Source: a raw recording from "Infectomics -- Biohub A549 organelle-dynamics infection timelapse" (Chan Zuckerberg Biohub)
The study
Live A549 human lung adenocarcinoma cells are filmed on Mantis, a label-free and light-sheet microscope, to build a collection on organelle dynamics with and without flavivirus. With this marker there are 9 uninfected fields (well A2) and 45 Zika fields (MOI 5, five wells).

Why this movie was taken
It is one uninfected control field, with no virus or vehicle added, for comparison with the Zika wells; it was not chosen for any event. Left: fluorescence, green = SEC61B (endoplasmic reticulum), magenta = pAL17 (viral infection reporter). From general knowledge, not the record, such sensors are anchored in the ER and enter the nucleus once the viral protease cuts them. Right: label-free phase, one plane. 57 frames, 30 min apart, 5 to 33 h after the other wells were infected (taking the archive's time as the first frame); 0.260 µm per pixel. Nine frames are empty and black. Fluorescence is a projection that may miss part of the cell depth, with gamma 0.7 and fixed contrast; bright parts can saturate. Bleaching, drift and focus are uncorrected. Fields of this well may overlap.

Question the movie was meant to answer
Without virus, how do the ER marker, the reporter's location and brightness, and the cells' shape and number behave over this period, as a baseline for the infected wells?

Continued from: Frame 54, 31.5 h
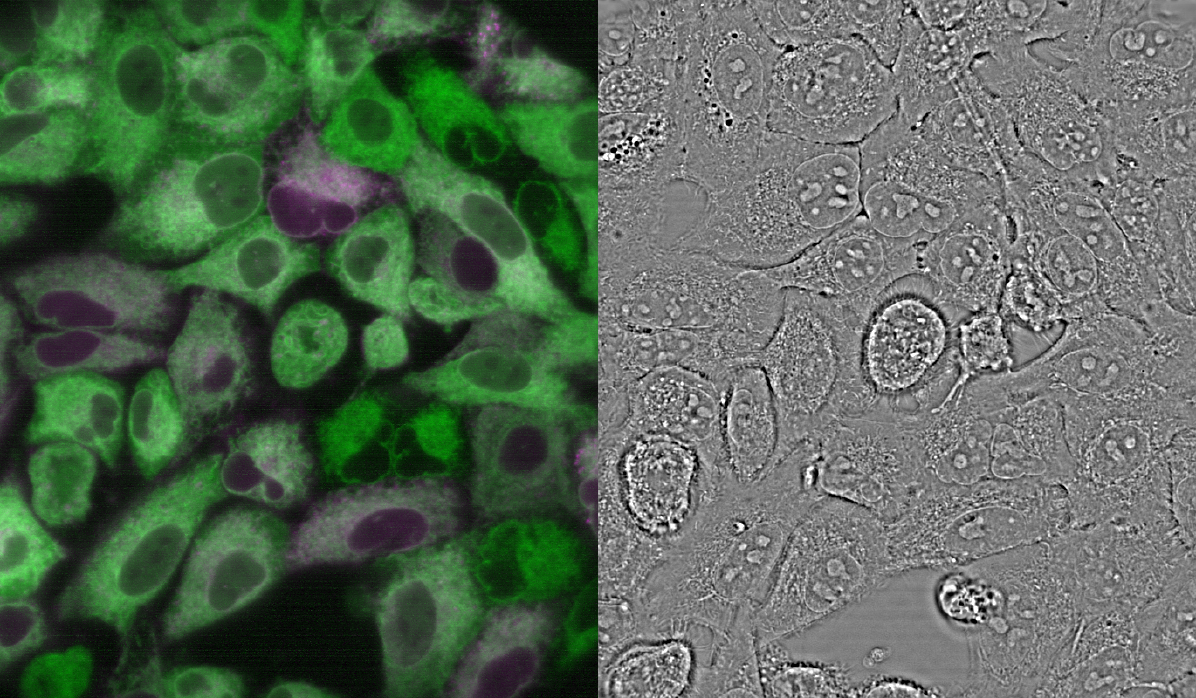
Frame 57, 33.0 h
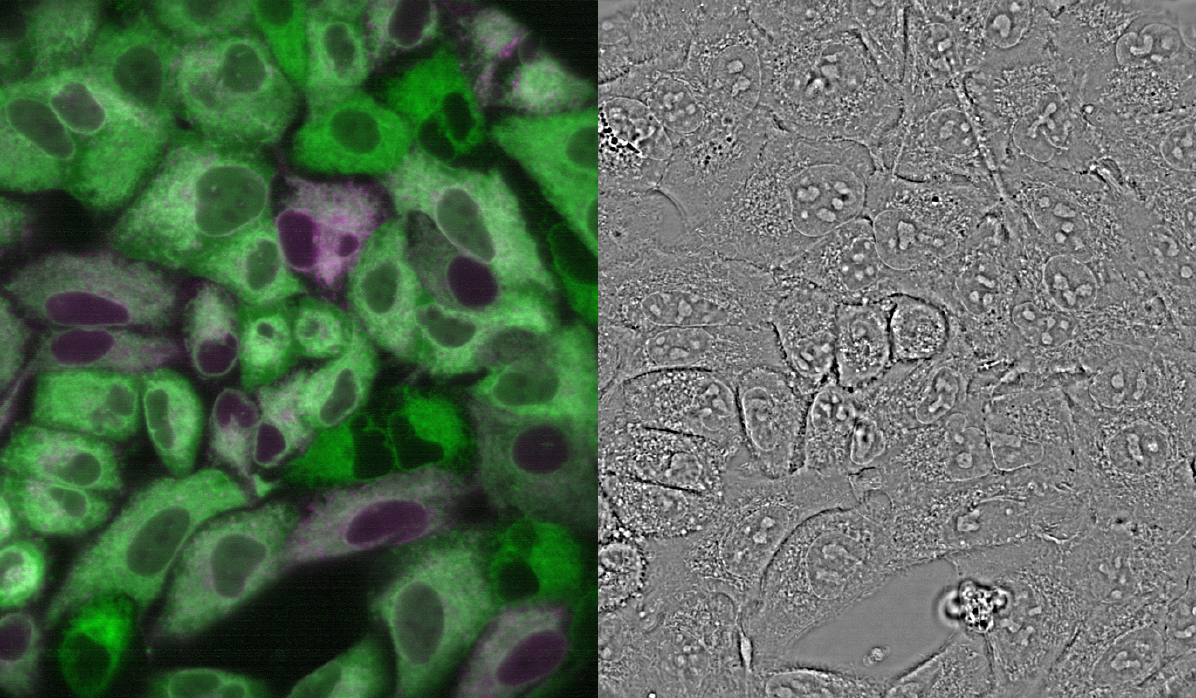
The suspected mitoses finish, and the uninfected field ends as a crowded but still incomplete layer. The lower-left cell was already two daughters by 32.0 h, while the large central cell stayed spherical then and became two compact cells by 32.5 h. All four have SEC61B-bounded nuclei by 33.0 h. The two blebbing bodies beside the central cell respread with visible nuclei by 32.0 h, so they were daughters, not apoptotic fragments.

The left-central pAL17 cell shows the reporter's cycle again. By 32.0 h it had rounded around band-like material, probably a metaphase plate, and lost its distinct nuclear signal. At 32.5 h two cells held faint, irregular nuclear pAL17, clearer by 33.0 h but still dimmer than their cytoplasm.

The pAL17-rich upper cell's lobes now look like one large and one small profile without mitotic rounding, either deep lobing or a separate fragment. As a baseline, faint nuclear pAL17, lobed nuclei and rounding all occur without virus. Nuclei brighter than their cytoplasm do not belong to it: pAL17 here stays at a median of about 0.55 of the surrounding cytoplasm, whereas many cells in Zika wells of this plate accumulate it to several times the cytoplasmic level.

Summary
These uninfected A549 cells work as a motile, proliferating epithelium. SEC61B marks an ER that stays continuous with the nuclear envelope, opens at mitosis and rebuilds around daughter nuclei. At 5.0 h the cells form islands covering about half the field; by 33.0 h they form a crowded layer covering roughly 90%, and visible nuclei have about doubled, from about 24 to about 49. Division did most of this, with spreading and migration helping. One round cell fragmented by 6.0 h, apparently by apoptosis, and its remnant stayed attached to neighbours without clear engulfment. Mitoses began at 7.0–8.5 h, clustered at 10–15 h and 17–20.5 h, paused visibly, then resumed at 24.0 h and became frequent from 26 to 32.5 h. Between divisions, cells ruffled, stretched on retraction fibres, contracted and respread, and squeezed past neighbours. A subset showed faint pAL17 in the nucleus, dimmer than in the cytoplasm. In several of these cells the nuclear contrast disappeared at mitosis and returned in the daughters, often within 30 min, probably through envelope breakdown and return of a small soluble pool. Nuclei were often lobed afterwards; some smoothed, others did not.

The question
The movie answers it well for behaviour and reporter location, less well for brightness. Without virus, SEC61B stays perinuclear and rims nuclei, reorganising mainly around mitosis, while its level differs widely between cells (5.0, 16.5, 33.0 h). Nuclear pAL17 has a median of 0.5–0.7 of the surrounding cytoplasm throughout and almost never exceeds it; nuclei look pAL17-positive mainly because SEC61B is excluded from them. In two Zika fields of the same plate, many nuclei become several times brighter than their cytoplasm from about 14.5 h. Faint nuclear pAL17, lobed nuclei or rounding therefore cannot identify infection, but nuclear accumulation above the cytoplasm can help to. Mean pAL17 over the cells falls by more than half by 19.5 h and then stays low. SEC61B falls by about 40% over the same time and partly recovers by 33.0 h. Early saturation hides part of both falls. An overlapping field of this well shows the same course and a Zika field shows similar early falls, so bleaching, focus or cell thickness probably contribute, and dimming alone says little about infection. Cells spread, round and respread, and their number rises clearly despite exchange at the borders. One field cannot give baseline rates or variation.

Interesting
Faint nuclear pAL17 without virus persisted between divisions and returned after them (18.5–19.0 h, 32.0–33.0 h). It exceeds what SEC61B shows over the same nuclei, so projected ER light alone probably does not explain it. Some cells may hold a small soluble pool, from host cleavage or incomplete ER anchoring. I am fairly sure of the cycling, not of its cause. Mock-infected cells with a related ER-anchored reporter showed no nuclear translocation [PMC9640912], which fits the lack of accumulation here. Immunoblotting sorted cells, a cleavage-site mutant and nuclear photobleaching would test it.

The binucleate cell entered mitosis with both nuclei, stayed round about an hour longer than some neighbours, and made two cells (17.0–19.5 h). The pooled chromosomes may have shared one functionally bipolar spindle, giving daughters of higher ploidy. I am confident of the division, unsure of spindle and ploidy. H2B and centrosome markers with chromosome counting would test it.

Nuclear lobes smoothed in some cells (21.0, 25.5, 28.0 h) but persisted in others. One SEC61B-rich cell with a curved nucleus regained a smooth one by 28.0 h and divided by 32.5 h, so the deformation did not block mitosis. Reversible lobes may reflect envelope regrowth or squeezing; persistent ones, missegregation or a weak lamina. This is moderately supported. Lamin and H2B imaging in sparse, confined and actomyosin-inhibited cells would separate these.

